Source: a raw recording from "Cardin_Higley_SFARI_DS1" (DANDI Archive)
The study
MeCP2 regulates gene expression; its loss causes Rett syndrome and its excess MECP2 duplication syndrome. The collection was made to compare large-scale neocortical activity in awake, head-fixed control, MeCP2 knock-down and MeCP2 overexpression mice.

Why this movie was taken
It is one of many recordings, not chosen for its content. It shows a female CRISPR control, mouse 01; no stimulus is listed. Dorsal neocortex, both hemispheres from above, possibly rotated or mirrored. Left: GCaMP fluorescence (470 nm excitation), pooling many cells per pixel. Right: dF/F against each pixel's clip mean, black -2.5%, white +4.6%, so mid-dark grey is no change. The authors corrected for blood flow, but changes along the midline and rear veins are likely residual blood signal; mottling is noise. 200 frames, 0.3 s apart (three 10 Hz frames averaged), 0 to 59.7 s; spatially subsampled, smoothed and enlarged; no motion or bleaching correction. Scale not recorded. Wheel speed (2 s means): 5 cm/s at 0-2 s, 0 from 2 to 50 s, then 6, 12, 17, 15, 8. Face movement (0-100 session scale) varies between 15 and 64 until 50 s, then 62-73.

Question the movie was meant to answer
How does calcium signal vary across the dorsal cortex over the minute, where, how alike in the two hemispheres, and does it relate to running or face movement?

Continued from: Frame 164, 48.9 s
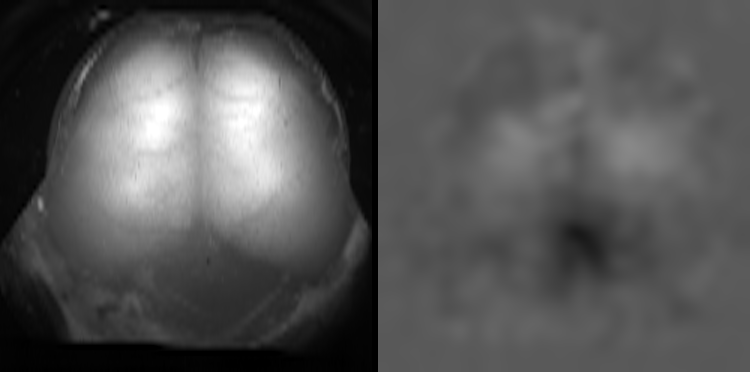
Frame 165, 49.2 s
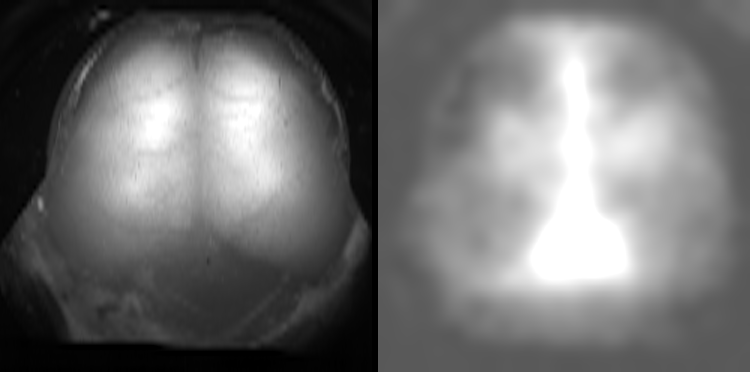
The whole dorsal cortex activates just before running resumes, in the broadest rise of the recording so far. Within 0.3 s calcium climbs above its clip mean across central, posterior and most frontal cortex in both hemispheres. The mirrored central patches, already raised at 48.9 s, strengthen to nearly 4% and remain distinct from the midline, so a neuronal rise in putative limb areas probably came first and then widened. Frontolateral cortex rises less, by about 1-1.5%, and its outer edge in one hemisphere stays near its mean.

The mean wheel speed is still zero until 50 s, so this may be movement preparation or rising arousal, and face movement is already fairly high (55 over 48-50 s). In other mice, whisker-pad movement starts seconds before walking and comes with cholinergic and noradrenergic activity (PMC10238096); whether cortical calcium itself rises before spontaneous walking differs between studies (PMC10120783).

Much of the size is doubtful, however. The midline sinus saturates along its full length, the rear junction flips from dark to saturated, and tissue behind the cortex brightens. No sideways shift is measurable, so blood displacement, or brain movement in depth as the body tenses, probably adds a broad non-neuronal rise.

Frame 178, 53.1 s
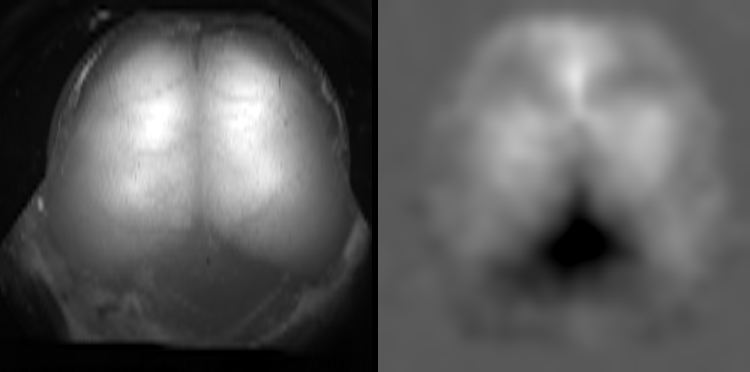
Running starts at about 50 s, and the cortex enters its first sustained high-calcium state. At 49.8 s the midline flare has shrunk, but calcium stays about 1-2% above its clip mean over most of both hemispheres, so the 49.2 s rise was probably partly neuronal. At 50.4 s the midline, rear junction and tissue behind the cortex flare again, so blood or movement residue accompanies running onset too. By 51.0 s the mirrored central patches are raised to the top of the display range while the rear venous junction is dark, which argues against spillover from vein residue. They stay as strong until 51.9 s, and posterior, lateral and much of frontal cortex is raised too, with a weaker frontal pair.

Stepping feedback and motor drive probably activate these putative limb areas, on top of broader arousal. This revives the 0 s link to stepping, although facial movement also rises now (64-67), so the two cannot be separated.

By 53.1 s the patches have faded to about 2.4%, although mean speed has doubled to 12 cm/s. Activity therefore follows running onset more than speed, perhaps through adaptation; in other mice too, the activation at walking onset declines as walking becomes steady (PMC10120783). The rear veins darken again, so delayed blood inflow may deepen the decline, especially posteriorly.

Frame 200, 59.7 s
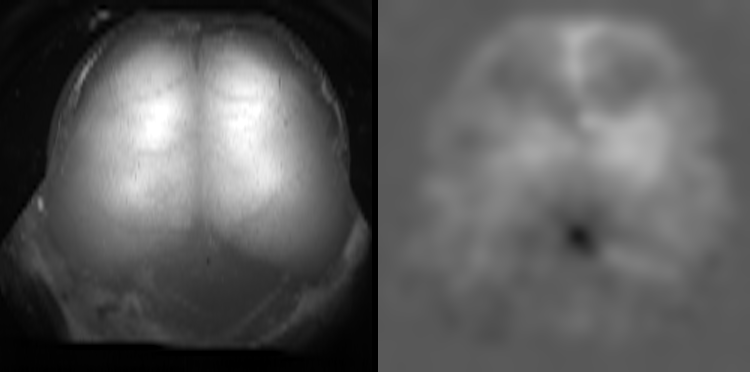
Running keeps the cortex in a raised state, with none of the cortex-wide lows seen during rest, but it goes on fluctuating. The putative limb patches sit mostly 2-3% above their clip mean through 55.2 s as speed reaches 17 cm/s, with a brief return to about 4% at 54.0 s, so they do not scale simply with speed.

At 56.1-56.7 s mirrored posterolateral areas, probably visual and neighbouring sensory cortex, rise from near their mean to as high as the central patches, about as strongly as just after running onset. The rear junction flares as this rise begins at 56.1 s but is weaker at 56.4 s, when the posterolateral areas peak as separate patches, so part of the rise is probably neuronal, through arousal or visual and motor input; in other mice, running enhances responses in primary visual cortex (PMC5030095). Because it comes near peak speed, it qualifies the earlier view that activity follows running onset more than speed.

The rise fades by 57.6 s, and as the mouse slows to about 8 cm/s the central patches remain raised but lopsided. The frontolateral pair stays only slightly above its mean, again suggesting separate drive. The junction's swing from raised at 57.6 s to very dark by 57.9 s is probably blood or movement residue. Face movement stays high throughout, so its effect cannot be separated from running's.

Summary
Cortical neurons take up calcium when they fire, and GCaMP reports this pooled across many cells. Callosal, thalamic and neuromodulatory inputs probably make matching areas of the two hemispheres change together. During slow walking at 0 s, calcium was raised in mirrored central patches, probably limb somatosensory-motor cortex, and fell there by 3 s as the mouse stopped.

From 3 to about 48 s, with the wheel still, the cortex alternated between widespread lows and brief rises. Abrupt rises came at 5.4, 18.3, 21.0, 27.0, 33.9, 42.3 and 46.5 s, and most collapsed within about a second. The longest lows, at 15-18 and 30-33 s, came when face movement was lowest. Frontolateral cortex often behaved separately, staying near or above its mean at 15.6-16.2 and 31.5-33 s and rising alone with frontal cortex at 39.9 s.

The central patches rose again at 48.6-48.9 s, before running resumed at about 50 s. Calcium then stayed broadly raised, including posterolaterally at 51 and 56.4 s. Blood residue, and perhaps brain movement in depth, probably distorted many changes, especially at the midline and rear veins; no sideways tissue shift was measurable.

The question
Calcium varies clearly in time and place: central cortex swings most among areas away from the veins, and frontal cortex often diverges (20.4, 33.9, 39.9 s). The hemispheres are closely mirrored at rest (correlation 0.94 for the central patches, 0.96 for posterior cortex, about 0.85 for frontal and lateral cortex) but sometimes unequal in strength (46.2, 59.7 s) or timing (2.1 s). Running accompanies raised central patches (0.0, 51.0-59.7 s) and an absence of cortex-wide lows, but most fluctuations occur without it. One stop and one onset cannot establish a rule, and calcium does not simply follow speed. Face movement does relate to calcium at rest: across 2 s means from 2 to 48 s it correlates with the central patches at about 0.65-0.70 and posterior cortex at 0.60, but hardly with frontolateral cortex (0.03-0.2). The vein signal correlates similarly, yet the central link remains (0.5-0.6) after vein and rear-tissue signals are removed. With 23 averages from one clip this is suggestive: the low at 42.0 s came with high face movement, and order within 2 s is unknown. Another resting clip of this mouse gave 0.44-0.48 centrally. During running, face and wheel cannot be separated.

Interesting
1. Frontal cortex falls before central cortex after the rises at 18.3, 21.0 and 42.3 s; after 33.9 and 46.5 s it only starts lower, and after 27.0 s it does not lead. This could be a travelling wave of reduced drive, or blood residue. Confidence is moderate for the order in those three and low for the cause. Test: measure regional lags at full frame rate, with frontal and central electrode recordings.

2. Abrupt rises repeatedly coincide with a flare at the rear venous junction, and the midline or a transverse vein darkens about 3 s after several of them, though not after 33.9 s. Twitches or brief arousals could displace blood or move the brain in depth, and then draw in blood. Confidence is high that the site recurs and low about the mechanism. Test: compare 405 nm and reflectance signals, GFP-only mice, and face and muscle recordings.

3. The central patches rise at least about 1 s before the wheel moves, and similar maps appear in both running periods (0.0, 59.7 s). In another clip of this mouse, central cortex also rose before the first 2 s bin with running. Limb circuits might prepare for movement, arousal may rise first, or the mouse may shift posture first. Confidence is low, from two onsets. Test: align many onsets to paw video, then silence motor cortex.

